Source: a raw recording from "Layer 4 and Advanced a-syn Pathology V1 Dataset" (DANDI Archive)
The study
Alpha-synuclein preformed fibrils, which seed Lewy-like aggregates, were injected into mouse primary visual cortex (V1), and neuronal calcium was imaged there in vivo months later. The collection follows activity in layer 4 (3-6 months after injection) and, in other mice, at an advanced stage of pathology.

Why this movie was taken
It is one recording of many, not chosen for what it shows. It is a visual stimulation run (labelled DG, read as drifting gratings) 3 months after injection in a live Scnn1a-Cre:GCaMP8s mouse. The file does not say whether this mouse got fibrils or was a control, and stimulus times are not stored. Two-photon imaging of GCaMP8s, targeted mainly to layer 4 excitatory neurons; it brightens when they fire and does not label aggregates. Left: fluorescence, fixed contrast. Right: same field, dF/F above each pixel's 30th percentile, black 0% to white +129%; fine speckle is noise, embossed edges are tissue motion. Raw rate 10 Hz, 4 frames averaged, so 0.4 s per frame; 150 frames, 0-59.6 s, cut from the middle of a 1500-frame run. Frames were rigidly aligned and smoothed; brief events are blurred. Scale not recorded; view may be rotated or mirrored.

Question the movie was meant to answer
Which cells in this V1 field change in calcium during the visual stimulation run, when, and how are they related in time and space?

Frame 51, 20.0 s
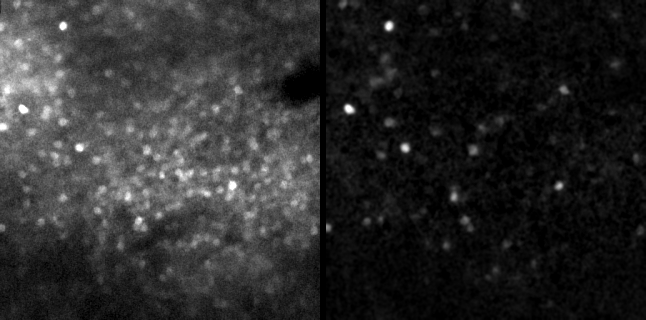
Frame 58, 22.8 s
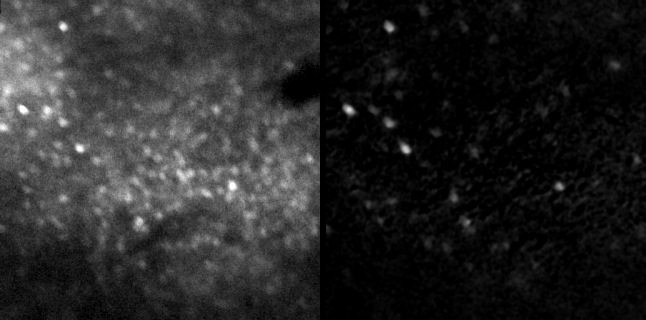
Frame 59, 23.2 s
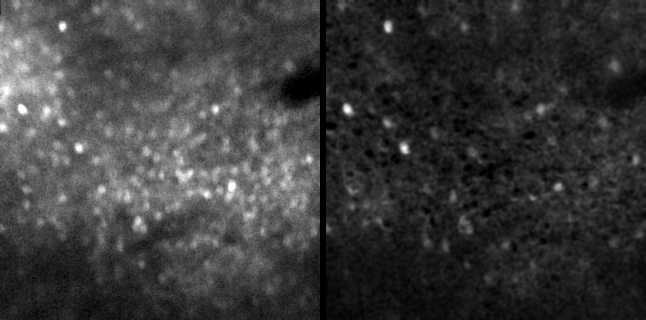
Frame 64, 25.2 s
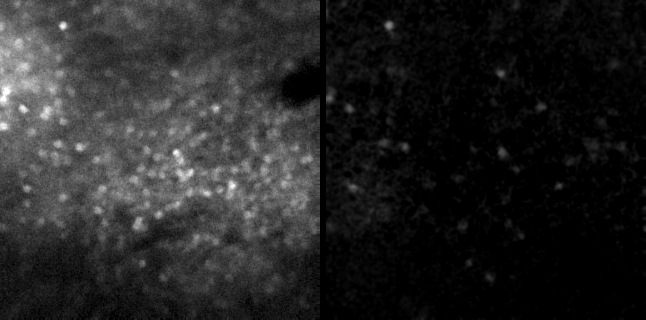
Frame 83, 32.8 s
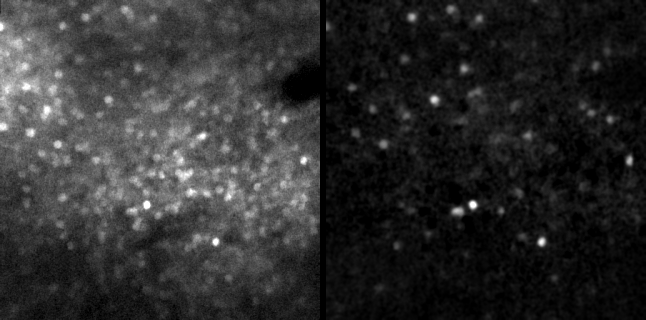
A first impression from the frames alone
Two partly overlapping-free ensembles seem to alternate B-C-B-C-B at roughly 10 s spacing. Seen in frames and notes: B is strong by 18.8 s, C forms from 27.6-28.8 s, B members return at 38.8-40.8 s, part of C returns at about 46-48 s, and B members join the closing set from 57.2-57.6 s. Near-silent lulls fall at about 26.4, 38, 45.6 and 55 s. The earlier notes report each return of about 18-20 s, but not that the two groups take turns. Established: slow fluctuations near 0.1 Hz in arousal, vessel tone and cortical excitability are known, and grating runs often cycle through stimuli. Inference: either a stimulus sequence that repeats two conditions, or a slow internal rhythm that gates which assembly fires. Only five turns are seen, returns are partial, and another visual run of this mouse showed no clear recurrence.

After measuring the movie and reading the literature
Two cell groups take turns; rhythm unproven
In one minute of mouse visual cortex, two non-overlapping sets of neurons (22 and 20 of 113 active cells) lit up in turn, six turns in all, but the turns are too few, and the other five recordings too unlike this one, to show a regular rhythm.

The tests that would settle a rhythm, the full run with stimulus log and pupil, cannot be run here, and the two that could came out against it: shuffling the order of 6 s blocks gives as much alternation (p = 0.32) and as strong a lag profile (p = 0.60).

What the first reader saw is nonetheless there. I re-registered the movie, took soma minus surround traces and named cells only from the two defining windows: 22 B and 20 C of 113 active cells, none strongly active in both. In the later turns B returns at about 39-41 s (15 of 22 cells), C at 46-53 s (13 of 20), B from 56 s (12 of 22), with at most 2 cells of the other group each time. Half of the C cells also fired at 10-12 s. Swapping labels among these cells never gave such late contrast (0 of 10,000). The order C-B-C-B-C-B holds over a twofold range of thresholds and breaks outside it.

The returns are group-level. Only 6 of 22 B cells follow the whole later pattern, 11 of 20 C cells fire in C2 alone, and up to 16 of the 71 remaining cells join a turn. Other groups are active at other times, so this is not a two-state system.

Could the processing have made it? There is no depth projection, and averaging 4 frames or the clip-wide baseline cannot make two sets of somata rise at different times, though averaging hides fast structure and the baseline sets the small negative scores. Excerpting could matter: 60 s of a 150 s run is short enough for a chance order. Focus change is a partial concern: weakly varying cells drift a little with the turns (r 0.45-0.73), but cells stay in place and the changes are not opposite as a plane flip needs.

No other movie shows the alternation (0 of 5), but the same mouse's second grating run had too few strong cells to be a fair test, and cells were not matched.

The cause is untested. A shared 4.0 s rhythm (p = 0.041) suggests a 4 s stimulus cycle; B and C outlast it with shallow dips, but the ranges overlap those of other mice. Repeated stimulus conditions, gaze, movement or arousal all remain open, so the reader's "stimulus sequence or internal rhythm" cannot be decided, and a third choice, chance order of slow states, is likeliest.

Opposed slow populations tied to arousal are known in cortex, with V1 cited (PMC6458908), and recurring V1 ensembles are known (PMC8376248). The record does not mention this and no source paper was found. What is left as new is one six-turn example in layer 4 of one mouse.

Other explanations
1. Stimulus sequence in which conditions preferred by B and by C recur, about 28%. For: mean brightness in the visual runs carries a 4.0 s rhythm with similar phase from run start (coherent peak over all periods p = 0.041; still peaks at 4.0 s without the main movie; at 4 s alone p = 0.026). This suggests a 4 s stimulus cycle (inference), and turns of 8-11 s would span 2-3 cycles. Weak in the same mouse's other run (amplitude 0.055, less than the spontaneous run's 0.074). Against, weakly: B and C hold through several cycles with small dips (0.11-0.21 residual sd/mean). On a matched measure the main movie's median is 0.17 (0.09-0.30) versus 0.36 (0.19-0.43) in rec_16238980, 0.25 in rec_16238779 and 0.20 in rec_16238892, so ranges overlap; the larger gap in a check used an unmatched measure. Test needed: stimulus log.

2. Internal slow rhythm near 0.05 Hz per full cycle gating two assemblies, about 5%. For: slow power (>8 s) is 0.79 of single-cell variance. Against: no rhythm beyond block shuffles; slow power 0.17 in this mouse's spontaneous run (different age, many weak cells). Test needed: full run, pupil.

3. Focus or tissue motion changing which cells are seen, about 5%. For: 99 weakly varying cells also drift along the B-C axis in the late window (r 0.73; 0.45 in the steadiest 49), and sharpness dips at 12-14, 35-37, 40.4-40.8 and 43-45 s. Against: displacement between B and C epochs at most 0.15 px; ten cells shown (5 B, 5 C) stay visible in place with neighbours little changed; a plane flip predicts opposite changes from the lulls in B1 and C1, but r is +0.08 (all) and +0.28 (steadiest); B2 begins at 38.8 s, before the blur at 40.4 s. Not excluded as a partial contribution.

4. Fibril pathology: untestable. The file does not give this mouse's injection and the indicator does not label aggregates.

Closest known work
Nearest, PMC6458908 (Okun 2019; passages read). Same: on infraslow times many cortical neurons fire against the population, largely set by arousal, and it cites V1 populations coupled positively and negatively to arousal. Differs: spiking, mainly prefrontal cortex, no two sparse layer 4 groups in turn. Left as new: only that such opposed slow groups appear in one layer 4 grating clip, in this order.

PMC8376248 (passages read). Same: coactive groups that recur in mouse V1 at rest and under gratings. Differs: layer 2/3, one grating, stability over weeks; no alternation in the passages read.

PMC8152899 (passages read): two complementary coalitions with arousal, but these are cell types in the visual thalamus.

PMC8643497 (passages read): nine months after striatal fibrils, raised activity and whisking-linked correlation in somatosensory layer 2/3; no alternating groups in the passages read.

PMC11015011 (not opened, search listing): groups activated or inactivated by a stimulus. PMC13333928 (not opened, search listing): ensembles alternately tied to burst or suppression under isoflurane.

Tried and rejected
- First registration script failed on a library argument and was rewritten.
- Blind search for any alternating pair: best fit was not the B/C pair (windows from 20.8 and 38.0 s, spacing 17.2 s), block-order p = 0.32.
- Lag-profile rhythm: 20.8 s was the raw peak, but relative to surrogates the largest excess is at 30.0 s, and block-order p = 0.60.
- Anticorrelation of scores outside the defining windows: absent, r = -0.06.
- Rotating-grating prediction (B1 more like B3 than B2): r 0.20 versus 0.15, not informative.
- Plane-flip test: first positive (0.84), weaker with local contrast (0.73, 0.45), and the opposite-sign prediction failed.
- Dip comparison with rec_16238980: narrowed after a matched measure.
- Spatial segregation: p = 0.16.
- One search was refused because the quota was used.

